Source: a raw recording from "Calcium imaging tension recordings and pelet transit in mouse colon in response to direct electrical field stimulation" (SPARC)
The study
The authors stimulate excised mouse colon directly and measure motility by tension recording, pellet transit and calcium imaging of the middle colon. Separate mice express GCaMP6f in interstitial cells of Cajal (ICC; Kit), cholinergic neurons (ChAT) or nitrergic neurons (nNOS). The colon is emptied and perfused with oxygenated Krebs-Ringer at 35 degrees.

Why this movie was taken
It is one of several Kit-GCaMP6f recordings, collected to see how ICC in the middle colon behave when the proximal colon is stimulated (20 Hz, 10 s). It was not chosen for its content and may be uneventful. Single widefield panel, 20x by the file name; grey is GCaMP6f, brighter when calcium rises, gamma 0.8. "Mp90" probably means male, postnatal day 90. There are 479 frames, each the mean of 5, about 0.25 s apart, over about 120 s if 0.05 in the name is seconds per raw frame. Stimulus onset is not clearly given ("-10s" is probably the duration), and scale is uncertain. Averaging blurs fast events; movement, focus changes and bleaching are uncorrected and can change brightness. One contrast is used throughout.

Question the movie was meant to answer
Does calcium activity in Kit-positive cells of the middle colon change around proximal stimulation, and if so when, where and how, as distinct from tissue movement?

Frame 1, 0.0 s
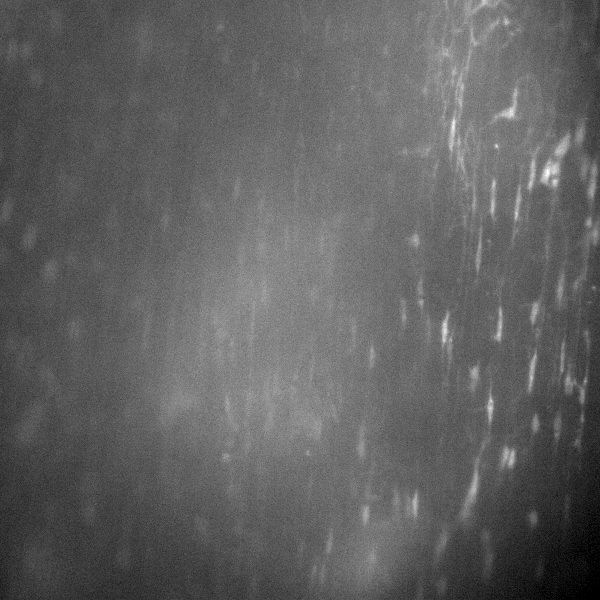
The middle colon wall is seen here through its interstitial cells of Cajal (ICC), the Kit-positive cells that pace smooth muscle and relay enteric nerve input to it. In other work, ICC release calcium from the endoplasmic reticulum, which opens Ano1 chloride channels. The resulting depolarization spreads through gap junctions into muscle and favours contraction. Cholinergic input generally increases this calcium release, while nitric oxide suppresses it (PMC6416298, intramuscular ICC). Stimulating the proximal colon should therefore test whether descending enteric pathways excite these distant ICC, silence them, or do one and then the other, perhaps with a rebound. A closely matching published protocol stimulates 30 s into a two-minute recording (PMC11937701), so this is probably the pre-stimulus period.

At this moment, many slender spindle-shaped bodies lie parallel to one another, and toward one side branched cells join in fine interlacing processes. Such an interconnected network fits the pacemaker ICC along the submucosal border of the circular muscle (PMC7806270), to which rhythmic activity in this preparation has been attributed (PMC11937701); intramuscular or myenteric ICC remain possible, because depth cannot be assigned from this view. GCaMP6f is bright in scattered cell bodies and some processes, with no obvious wavefront or uniform activation. A single frame cannot separate high calcium from strong reporter expression or better focus; the dim, blurred cells across the rest of the wall may simply lie out of the focal plane.

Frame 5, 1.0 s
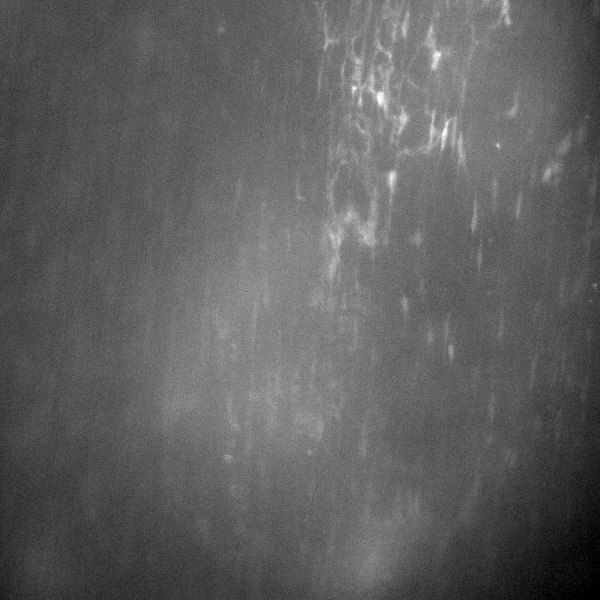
Calcium activity is sweeping through the ICC network: branched cells switch on one after another while the spindle cells that were bright at the start recover. Activation enters the network beside the spindle field and recruits neighbouring cells progressively farther from it, mainly across the spindle axis, reaching a previously silent group of branches and cell bodies by 1.0 s. Behind it, most spindle cells fade within about a second, probably as stores are refilled and calcium is extruded.

The cells and a small fixed spot hardly shift, so movement cannot explain this sequence. Such spread probably reflects depolarization through gap junctions, with voltage-dependent calcium entry triggering release in the next cell, though sequential nerve input remains possible. Blurred cells on the far side of the field also fade, perhaps ending separate activity.

The opening frame therefore caught activity already under way, probably spontaneous if stimulation comes 30 s into the recording as in the published protocol (PMC11937701).

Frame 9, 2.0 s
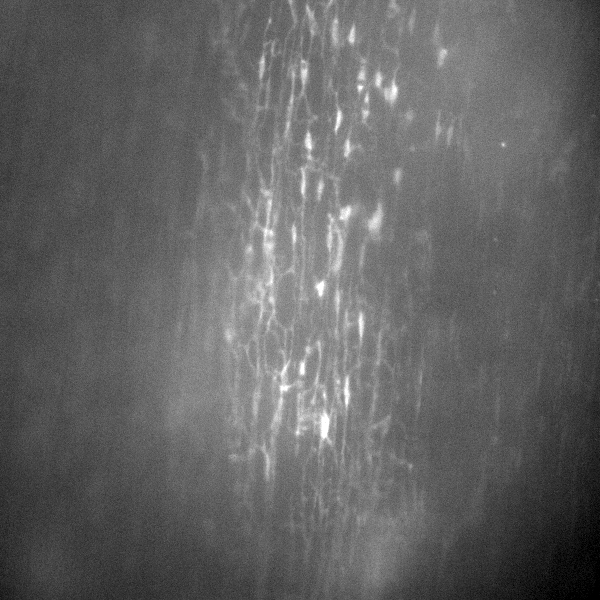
The calcium wave keeps invading silent ICC, both across the spindle axis and, over a longer distance, along it, until a long band of linked cells is active. One cluster well ahead along the axis brightens by 1.3 s, before the cells between it and the main front fill in. Cells on its far side then join, including some back toward the recovered spindle field. Depolarization may have reached this cluster through out-of-focus cells, or nerve input or a local pacemaker may have fired it separately, so simple cell-to-cell relay is not the only explanation.

Behind the front, fine processes dim while many cell bodies stay bright. Thin processes probably clear calcium faster because they have more membrane per volume.

The tissue now shifts slightly, as cells and the fixed spot move the same way, perhaps because muscle is beginning to contract. The shift is too small to explain whole new cells appearing in order. Nothing yet links the wave to stimulation.

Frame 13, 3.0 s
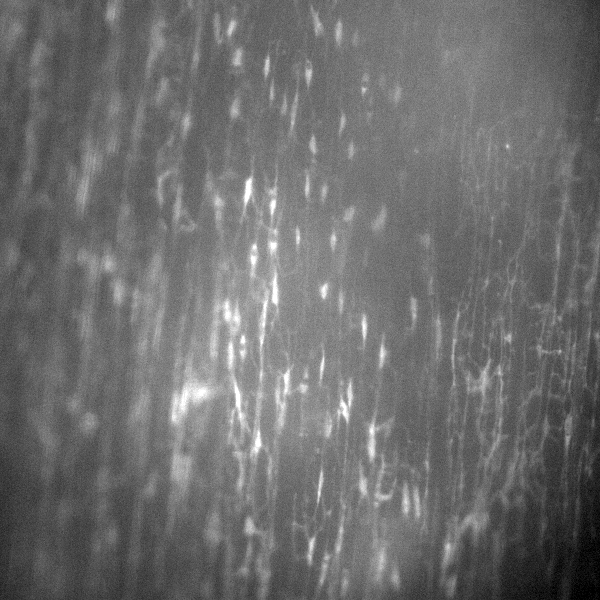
The calcium wave now sweeps through the rest of the ICC sheet on the band's leading side, while the opposite flank, where the opening spindle cells had fired and recovered, activates again. On the leading side, the nearest cells brighten by 2.3 s and the most distant by 2.8-3.0 s. Long strips along the spindle axis switch on almost together, while recruitment across them takes longer. Coupling is therefore probably stronger along the cells than between neighbouring rows. These cells are out of focus, so the wave may also be passing through ICC at another depth.

On that second, re-firing flank, a fine branched network appears at 2.5 s and then fills in along the axis. Its ICC have therefore regained excitability within about 3 s. Activity may have travelled back there around the band's end, where cells joined just beforehand, as in a re-entrant loop, but hidden cells, nerves or a local pacemaker could also have started it.

Within the old band, processes again fade before many cell bodies, supporting faster clearance in thin branches. Tissue shift remains slight, and no stimulus link is established.

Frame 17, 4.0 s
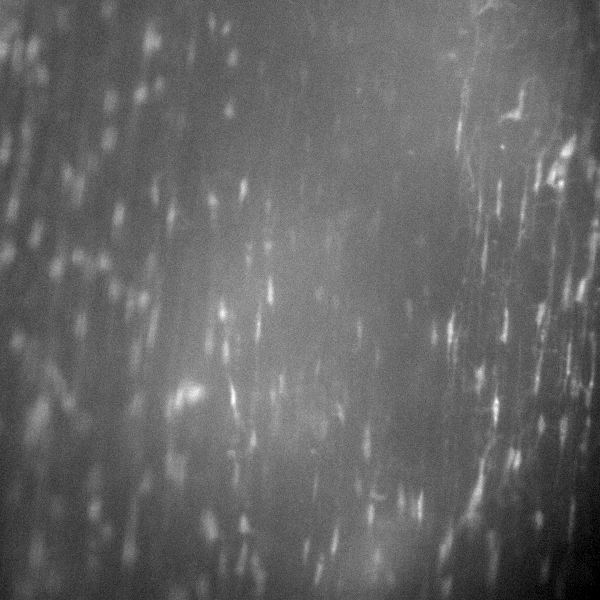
The calcium wave is now mostly recovering, but on the second flank it still advances along the spindle axis. There, the fine network extends lengthwise by 3.3-3.5 s, then fades as spindle cell bodies stand out by 3.8-4.0 s. These are the same bodies that were bright at 0 s, so these ICC have fired twice within about 4 s. Branched cells farther along brighten from 3.5 s, and new processes appear beyond them at 4.0 s, so the front is probably still relaying between coupled ICC. Bodies there peak after their processes, so besides slower clearance, calcium may start in the thin branches and reach the body later. A slight change of focus could add to this switch.

In the older band, the cells nearest the middle of the field fade first and those toward the leading side last, roughly the order of recruitment. The leading-side sheet also loses its long strips but keeps its cell bodies. Cells and the fixed spot shift together slightly, far too little to explain this ordered recovery. Nothing shows inhibition or a link to stimulation.

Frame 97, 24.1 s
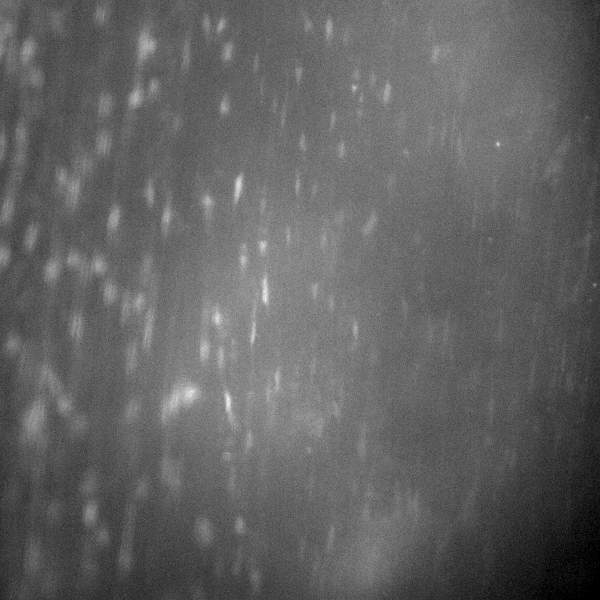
The ICC network fires repeatedly, about every 5 s, and returns to near silence between events. Complete waves cross mid-field at about 7, 12, 17 and 22 s, and the network is now recovering from the last. At 20.1 s only faint cell bodies remain on the leading side, the tail of the preceding wave. The newest wave begins on the second flank by 20.6-21.1 s, crosses the spindle axis and reaches the far leading-side cells by about 23 s. The second flank recovers first; at 24.1 s the leading-side bodies remain active.

The entry site moves between waves. The wave near 7 s starts in mid-field, at one branched cell cluster by 6.3 s, and reaches the second flank about half a second later; by 17 and 22 s the flank leads. That cluster still fires ahead of its neighbours, favouring a hidden path or local initiation. Thin branches activate first and fade to leave spindle-shaped bodies, so many spindles are probably bodies of one branched network.

In other work, submucosal pacemaker ICC of mouse colon produce propagating calcium waves about 15 times a minute, driven by voltage-dependent calcium entry (PMC7806270), a rhythm close to this one. The nearly unchanged cell positions rule out movement as the cause. The regular rhythm and intact propagation give no sign of strong inhibition.

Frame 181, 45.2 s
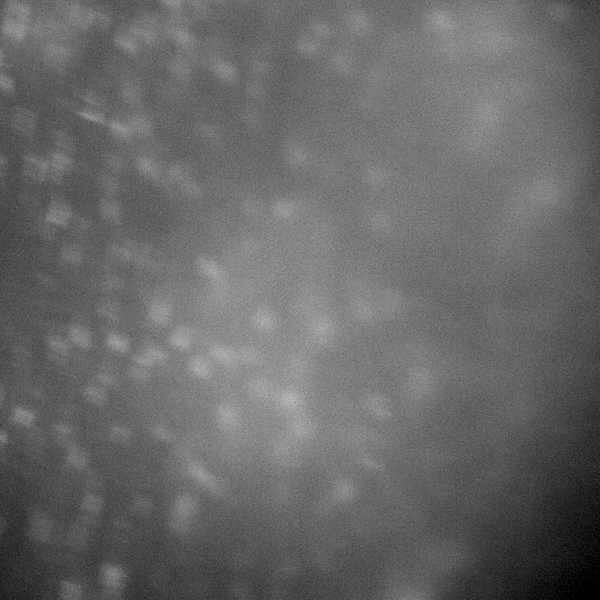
The ICC network keeps firing complete waves, but its rhythm is disturbed and the colon wall moves strongly, probably because muscle is contracting. Waves cross mid-field at about 27, 33, 38 and 42 s. The 6.2 s gap before 33 s is longer than the earlier gaps of about 5 s, and the gap before 42 s is only 4.1 s. In the published protocol stimulation starts 30 s into the recording and lasts 10 s, and nearly all nitrergic neurons of the middle colon respond to it (PMC11937701). If that applies here, the late wave fits brief inhibition, though the wave before it had already crossed unusually slowly. At 31.9 s the early mid-field cluster fires first, just before the second flank.

The wall begins sliding away from the second flank at about 37 s, before the 38 s wave, and moves about a sixth of the field width by 42 s. A pull from contraction elsewhere could do this, since proximal stimulation evokes a distal pre-contraction after about 8 s (PMC11937701). The next wave activates the second flank by 41.4-41.7 s, mid-field by 42.2 s and leading-side bodies by 43 s. The wall then reverses, travelling more than a third of the field toward the second flank by 45.2 s and leaving focus. This order fits ICC depolarization driving local muscle, with extra cholinergic drive or reduced nitrergic inhibition perhaps explaining the strength.

By 45.2 s mid-field cells have faded while many leading-side bodies remain visible, but motion and defocus make calcium levels unreliable. The cross-axis streaks are probably motion blur, not newly active processes.

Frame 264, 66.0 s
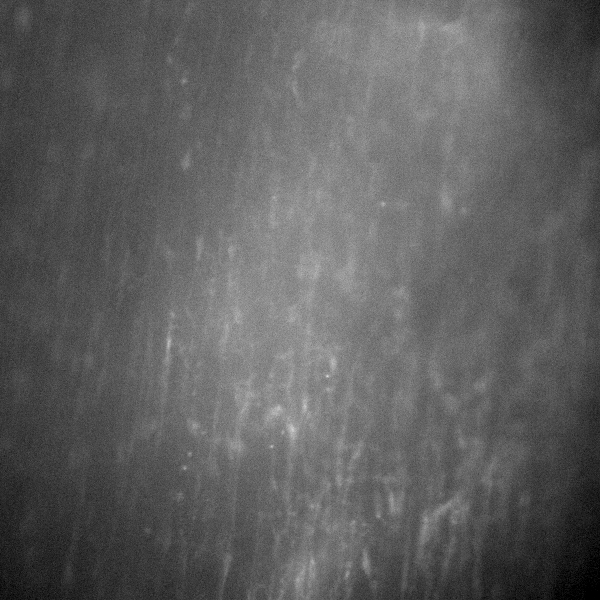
The ICC network now fires faster than before the contraction. Even while the wall is blurred and displaced, the whole field brightens and falls silent in turn, with waves crossing mid-field at about 47, 50.6, 54.4, 58.4 and 62.3 s and another entering at 66.0 s. The shortest gap, 3.5 s, follows the strong contraction; later gaps settle near 3.9 s, against about 5 s before 25 s. Because brightening recurs in every part of the field in the same order, movement alone cannot produce the rhythm. The quickening fits excitation after stimulation, although stretch of the wall could do the same.

The wall swings back between 47 and 51 s, then relaxes slowly along the spindle axis while the second flank stays defocused. Branched cells at one end of that flank are faintly active at 62.0 s and again at 66.0 s. In between, the wave crosses mid-field by 62.5-63.0 s and reaches the leading-side cells by about 63.5 s. The repeated start favours a pacemaker at or beyond that flank.

Mid-field and the leading side are back in focus, so branches lighting by 63.0 s and bodies outlasting them at 64.0-65.0 s is probably a real calcium sequence. Calcium probably enters through the thin branches first, and bodies clear it more slowly.

During this wave the wall only drifts, by about a twentieth of the field, against half the field in the strong contraction and its peak at 47 s. An ICC wave alone therefore does not fix the size of movement; nerves or local muscle excitability probably set the strength, or muscle elsewhere pulled this region. No silence outlasts a normal cycle.

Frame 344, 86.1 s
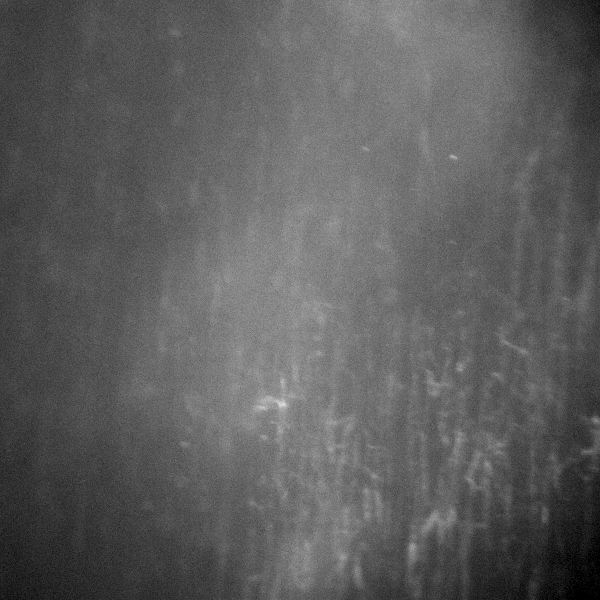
The ICC network has kept a steady rhythm of about 4 s, with waves crossing mid-field near 66, 70, 74, 78 and 82 s and the next already entering from the second flank. Recruitment from that flank to the leading side now takes only about 0.3-0.7 s, against 1-2 s for the waves of 17-43 s that started there, so conduction is faster or more of the sheet is excited at once. One star-shaped mid-field cell, at the cluster that fired early before, fires with that flank, ahead of its neighbours, at both 82.1 s and 86.1 s. Such repeatability favours a fixed early site or a hidden coupled path over chance nerve input. Fine branches light across mid-field by 82.6 s, leading-side bodies follow by 83.6 s, and nearly all cells are silent by 85.6 s.

Brisk movement accompanies this last wave. The wall jerks toward the second flank once the wave has crossed mid-field, by about a twentieth of the field within a second, then drifts back as the next begins, so the blur at 83.1 s and the streaks now are partly motion. Muscle is probably contracting in step with the wave, far more weakly than at 42-47 s. The wave at 62 s came with a shift of similar size but slower and in the opposite direction, so nerves or muscle excitability probably shape the response.

Body-only activity persists in focus at 84.1 s, so processes do recover first. No lasting inhibition is visible: any effect left by stimulation looks excitatory, since the rhythm remains faster than at the start.

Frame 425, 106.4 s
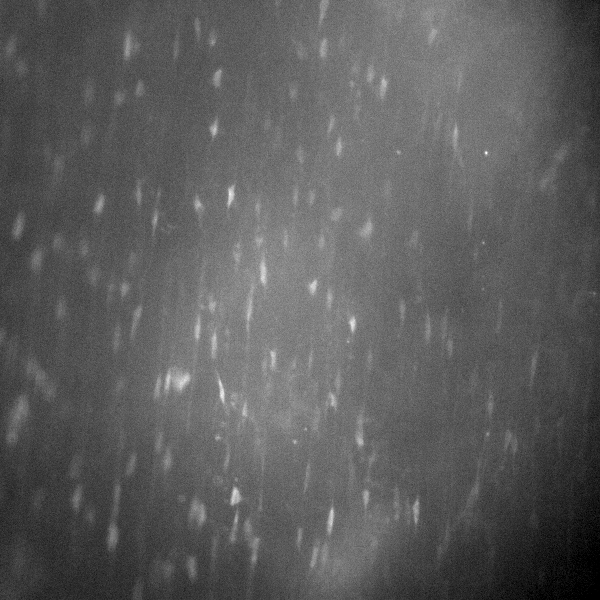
The ICC network still fires full waves, now slightly more slowly at about every 4.4 s, and the colon wall becomes quiet again only after about 98 s. Waves cross mid-field near 86.4, 91, 95, 100 and 104 s. The wave at 95 s comes with another jerk, in which the wall slips away from the second flank and then swings back toward it by about a fifteenth of the field as mid-field lights. Cell bodies are fading in the same pattern at 102.4 and 106.4 s, with near silence at 103.4 s and one complete wave between. The second flank lights by 103.7-103.9 s along with the same star-shaped mid-field cell, which again fires early. Branches cover mid-field by 104.4 s, leading-side bodies are active by 104.9 s, and the second flank recovers first.

In that star-shaped cell, fine processes brighten at 103.9 s, then its body within 0.25-0.5 s. With cells holding position and focus, this is the clearest evidence that calcium rises first in thin branches, probably by voltage-dependent entry, then in the body, where clearance is slower.

The waves at 100 and 104 s are as complete as the one at 95 s yet hardly move the wall, so contraction in step with each wave is not obligatory. Nerves or muscle excitability probably gate that step. If stimulation occurred, it left no lasting ICC suppression.

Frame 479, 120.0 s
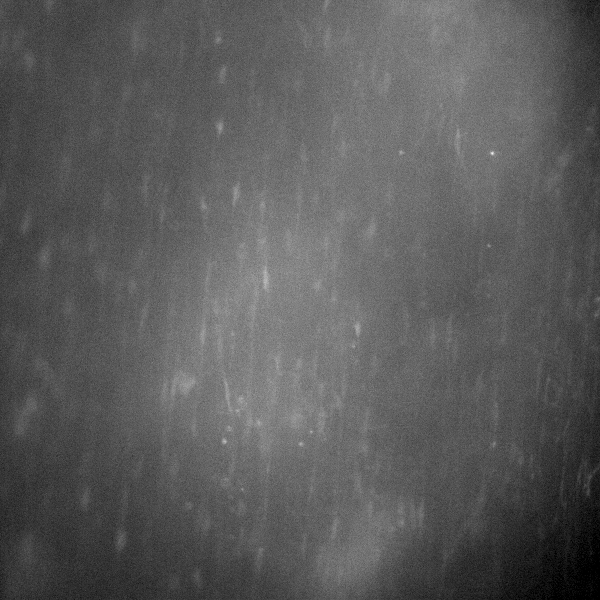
The ICC network is almost silent again after another complete calcium wave, and the next is already entering: fine processes on the second flank glow faintly at 120.0 s, as they did at 116.0 s. Waves cross mid-field near 108.5, 113 and 117 s, so the cycle of about 4.3 s persists to the end, still shorter than the 5 s at the start. The star-shaped cell again fires early, at 116.5 s. Branches fill mid-field by 117.0-117.5 s, including cross-links that could carry depolarization between the parallel strands. Leading-side bodies appear by 118.0 s, then all fade.

Branches precede bodies again, but timing alone cannot separate calcium entry from store release; my preference for entry rests on other work, in which blocking voltage-dependent entry disrupts these waves (PMC7806270).

The wall jerks once more as the 113 s wave passes mid-field, about a twentieth of the field toward the second flank, then drifts back and rocks more gently with the last wave. This fits muscle responding to the wave, or a pull from elsewhere, and is too small to create the wave.

The opening waves, at 0-4 s and near 7 s, took a clearly different route, through mid-field before the second flank; most later ones entered from the flank. That change came well before 30 s, the onset in the published protocol (PMC11937701), so it was probably spontaneous.

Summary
Kit-positive ICC in this middle colon act as one linked, rhythmically active network, probably the pacemaker ICC along the submucosal border (PMC7806270, PMC11937701). A calcium wave crosses from row to row of spindle-shaped bodies, recruits most rows lengthwise almost at once, and leaves near silence. Coupled depolarization with calcium entry and store release probably drives it. Thin branches light before bodies and recover before them.

The network fires 27 complete waves. The opening spindle field fires, recovers and fires again within about 4 s; the first two waves pass through mid-field before that flank, and most later ones enter from it. Waves come about every 5 s until 27 s, then after gaps of 6.2, 5.2, 4.1 and 4.9 s. The shortest gap is 3.5 s, at 47-51 s; gaps are 3.8-4.1 s until 82 s and mostly 4.2-4.5 s to the end. Blur does not hide the waves at 43-60 s.

The wall stays fairly stable until about 37 s, slides a sixth of the field away from the second flank by 42 s, then swings half the field back toward and past its starting place by 47 s and returns by 51 s. Smaller shifts follow, with brisk jerks near 83, 95 and 113 s. Contraction here or elsewhere probably caused this, but complete waves go with very different movements.

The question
Largely, yes, if the stimulus ran at about 30-40 s. That timing is inferred: a matching published protocol stimulates 30 s into a two-minute recording (PMC11937701), and in two sibling recordings of nitrergic and cholinergic neurons the neurons respond together from about 31 to 41 s on this frame count. ICC waves then continue through stimulation; one is about a second late at its start, which fits brief inhibition but is a single event, and only one of three sibling ICC recordings shows a similar, smaller delay. The wall starts moving about 7 s after onset and contracts strongly after the stimulus ends, while the ICC rhythm rises from 12 to about 17 waves a minute, then falls slowly to 14. All three sibling ICC recordings also move from about 36-38 s and quicken afterwards, so this is probably evoked. An unstimulated recording is still needed to exclude a chance motor complex.

Calcium changes are distinct from movement: before 30 s and at 100-106 s, cells fire in sequence while holding position. Brightness at 42-50 s is unreliable because of blur and defocus, but wave timing is not. No silence outlasts a normal cycle after stimulation.

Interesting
1. The ICC rhythm quickens after the strong contraction, and waves cross the sheet faster, in 0.3-1 s instead of 1-2 s for earlier waves that started on the flank. Cholinergic drive, rebound from inhibition, stretch or a change of pacemaker could each cause this. I am sure of the quickening, but not of its cause. Repeating the stimulus with atropine, nitric oxide synthesis blocked, or a muscle-relaxing myosin inhibitor would separate these.

2. Calcium rises in branches 0.25-0.5 s before bodies, as in the star-shaped mid-field cell at 103.9 s. That cell's cluster fires before its neighbours in many waves, and before the second flank at 6.3 and 31.9 s. Branches may carry the wave, and this cell may be an early site. I am confident of the order, less so of its role. Fast confocal imaging with calcium-channel, store-release or gap-junction blockers would test entry, release and coupling; ablating the cell would test its role.

3. Complete waves can pass with little movement (before 30 s, and at 100 and 104 s) or with a jerk (83, 95, 113 s), so the step from ICC to muscle may be gated. I am moderately sure, since muscle elsewhere may pull this region. Simultaneous muscle voltage and local tension recording, with nitric oxide synthesis blocked, would test it.

